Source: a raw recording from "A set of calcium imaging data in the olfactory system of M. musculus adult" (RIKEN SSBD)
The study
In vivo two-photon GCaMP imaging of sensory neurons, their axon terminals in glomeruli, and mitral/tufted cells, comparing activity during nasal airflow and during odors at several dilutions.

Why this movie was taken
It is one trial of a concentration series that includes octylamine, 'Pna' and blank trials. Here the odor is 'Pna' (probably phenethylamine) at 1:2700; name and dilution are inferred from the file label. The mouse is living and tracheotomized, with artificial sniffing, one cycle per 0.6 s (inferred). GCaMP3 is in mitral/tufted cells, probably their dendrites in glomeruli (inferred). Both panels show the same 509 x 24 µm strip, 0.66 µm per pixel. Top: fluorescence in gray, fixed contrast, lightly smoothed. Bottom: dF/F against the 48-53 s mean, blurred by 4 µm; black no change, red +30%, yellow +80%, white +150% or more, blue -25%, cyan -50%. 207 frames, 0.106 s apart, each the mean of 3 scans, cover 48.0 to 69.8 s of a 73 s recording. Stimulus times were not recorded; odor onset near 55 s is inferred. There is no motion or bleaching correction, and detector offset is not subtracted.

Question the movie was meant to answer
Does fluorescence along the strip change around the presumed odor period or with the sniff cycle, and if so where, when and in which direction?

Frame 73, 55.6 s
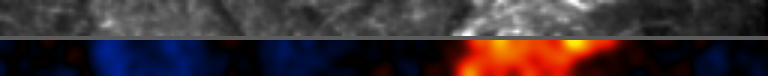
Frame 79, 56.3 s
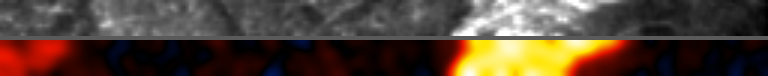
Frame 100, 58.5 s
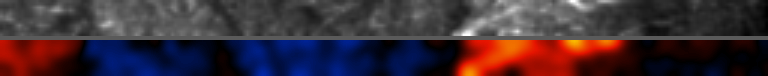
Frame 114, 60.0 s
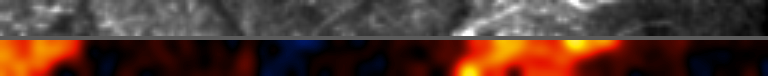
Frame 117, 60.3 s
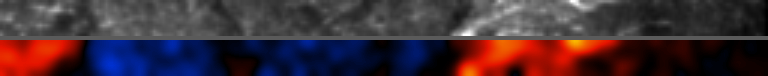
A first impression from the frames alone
Two glomeruli driven by the same sniffs follow opposite courses: one peaks early and runs down, the other builds for about 6 s and outlasts it. Seen: the main responder turns on at 55.5 s, reaches about 80-125% above baseline by 56.3 s, then steps down on each 0.6 s cycle and is at its pre-odor level by 62.6 s. The near-end patch starts weakly at 55.7 s, climbs over successive sniffs to about 60% at 61.8 s and reaches baseline only near 66 s. Both rebound on the same cycles, so a shared change in odor concentration cannot by itself explain opposite envelopes. Established: adapting and facilitating glutamate input onto mitral/tufted dendrites is reported even for one odor (PMC8059884). Inference: different receptor affinity, receptor adaptation, presynaptic inhibition or different cell types could set the course. The notes report the same order in another trial of this odor and in two octylamine trials, so it may belong to the glomerulus rather than the odor. A blank trial gives about 10% at the near end, so part of that rise is not odor.

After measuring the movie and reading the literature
One odor patch fades while another slowly builds
In one mouse, in four of four odor trials and not in the one blank, one patch of olfactory bulb lit up at once and faded while another, about 0.3 mm away, brightened over the same roughly six seconds and stayed lit for seconds after the odor ended; earlier work describes both kinds of response, and the cause here is untested.

Untested first: sensory terminals, glutamate, delivered concentration and repeats were not available, so the cause is not shown. All data are one mouse, one strip, one trial per condition.

Mitral and tufted cells send dendrites into glomeruli, each fed by sensory neurons with one receptor. The claim is that two patches given the same sniffs take opposite courses. In 4 of 4 odor trials the main patch falls and the near-end patch rises between the first and last seconds of odor; in the 1 blank neither does. All five sub-strips of each patch agree in sign in every odor trial. Here the main patch starts at 55.6 s, reaches 73% and runs down to 28%; the near-end steps to 25%, stalls, climbs to 49% and returns near 66 s.

This movie is the weakest of the four. Its near-end gain of 0.18 barely exceeds the largest drift between windows of the blank, 0.14, and its last step overlaps a strip-wide bump at odor end. The other three gain 0.39 to 0.84. Frame averaging, blur and the fixed baseline cannot create envelopes lasting seconds or link patches 0.3 mm apart; the excerpt does cut off recovery in octylamine 1:900.

I favor different slow input dynamics in two glomeruli, about 55%. The near-end is slow at 88-105% while the main patch is fast at 78-84%, so displayed size does not set the course, and the main patch's quick fall shows that the indicator is not the limit. Several results cut against a stronger reading. The near-end resembles a slow low-pass of the main trace (R2 0.81-0.92), so separate drives are not proven. At octylamine 1:900 a third patch rises with the near-end and a fourth later still. Near-end half-rise varies from 1.1 to 3.3 s. Lingering odorant, about 28%, explains the long tails and the main patch's 11-16% residue after octylamine 1:900, but fits Pna poorly. Release from inhibition is less likely, since the near-end slope changes five-fold while the main slope hardly moves. Octylamine carry-over may make the two odors one.

The record has no paper, and the likely source, Iwata and colleagues 2017, could not be found or read. The nearest opened paper, PMC8059884, already reports fading and building glomeruli side by side, slow return after odor, and the shift with concentration. What is left is narrow: one pair of patches keeps this order across two amine labels and three dilution labels. It is a new case of a known kind.

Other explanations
1. Odorant accumulates and lingers near some receptor neurons (sticky amines, mucus, slow delivery), about 28%. For: low-pass plus saturating curve fits near-end octylamine traces (R2 0.92, 0.98, tau about 8 s); half-rise shortens and the tail lengthens at the stronger label; main itself keeps 11-16% to the end of octylamine 1:900, as lingering odor would give. Against: poor for Pna (R2 0.65-0.76); needs only a 1.6-fold effective change for a labelled 9-fold one; main's fast shut-off then requires adaptation; near-end starts later at the stronger label (10% at 1.23 s against 0.94 s).
2. Release from lateral inhibition as main runs down, about 9%. For: envelopes anticorrelated -0.64 to -0.98; the x 100-205 patch is suppressed during octylamine then rises. Against: any rise and fall anticorrelate; near-end slope is 4-22 %/s while main slope stays -8 to -12 %/s; at odor end in octylamine 1:8100 main collapses while near-end gains little, 76 to 86%.
3. Valve, airflow or slow blank drift, about 3%. The blank near-end rises 3-11% over the odor window with no trend (rho 0.02) and its windows vary by up to 14%. This could be a large share of this movie's rise, not of the other three.
4. Motion, focus, bleaching, scaling, about 2%.
5. Octylamine carry-over in Pna trials, not testable. Pna traces look like smaller octylamine traces, and 1:8100 gives slightly more than 1:2700. It would cut the two odors to one, not the opposite courses.
The remaining about 3% is causes not listed.

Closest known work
Nearest: PMC8059884 (opened). Same: adapting and slowly facilitating glomeruli side by side for one odor, prolonged rises returning slowly after odor, more adaptation in the most sensitive glomerulus and slow rises in weakly responsive ones at higher concentration (Fig. 5E text), glutamate matching M/T calcium. Differs: other odors, 2-8 s pulses, mostly glutamate. Left as new: only that one patch pair keeps this order across two amine labels and three dilution labels in one mouse.
PMC8578712 (opened): slow adaptation and facilitation under artificial inhalation; blocking multisynaptic excitation mainly lessens adaptation; GABA-B block changes gain, not inhalation-linked timing.
PMC8474650 (opened): varied M/T glomerular output, some slow increases, complex courses in 62 of 500 and not seen in input, which favors a bulbar origin; repeated pulses.
PMC3610170 (opened): M/T glomeruli habituate sniff by sniff; no opposite courses in the passages read.
PMC4672005 (opened): concentration and adaptation change M/T spiking; no glomeruli.
PMC4585128 (abstract only): habituation after 30 s of odor, attributed to reduced peripheral input.

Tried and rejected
- Detrended cycle-by-cycle correlation as a test of shared drive: weak, 8 cycles, not decisive.
- One low-pass plus Hill model for all trials: good for octylamine, poor for Pna.
- Release from inhibition by slope comparison: not proportional.
- Near-end as low-pass of main: fits fairly (R2 0.81-0.92) with a free time constant per trial, so it weakens the claim of separate drives.
- Registration of octylamine 1:900 jumped up to 140 px because the bright pattern changed; that value is discarded, so drift is unmeasured there.
- Gray-panel amplitudes are about twice the color-panel ones, probably from the contrast floor; used for shape only.
- My first statements that neighbouring patches do not share the slow course, and that near-end is slow to the same degree in every trial, failed the check in a check and are withdrawn.

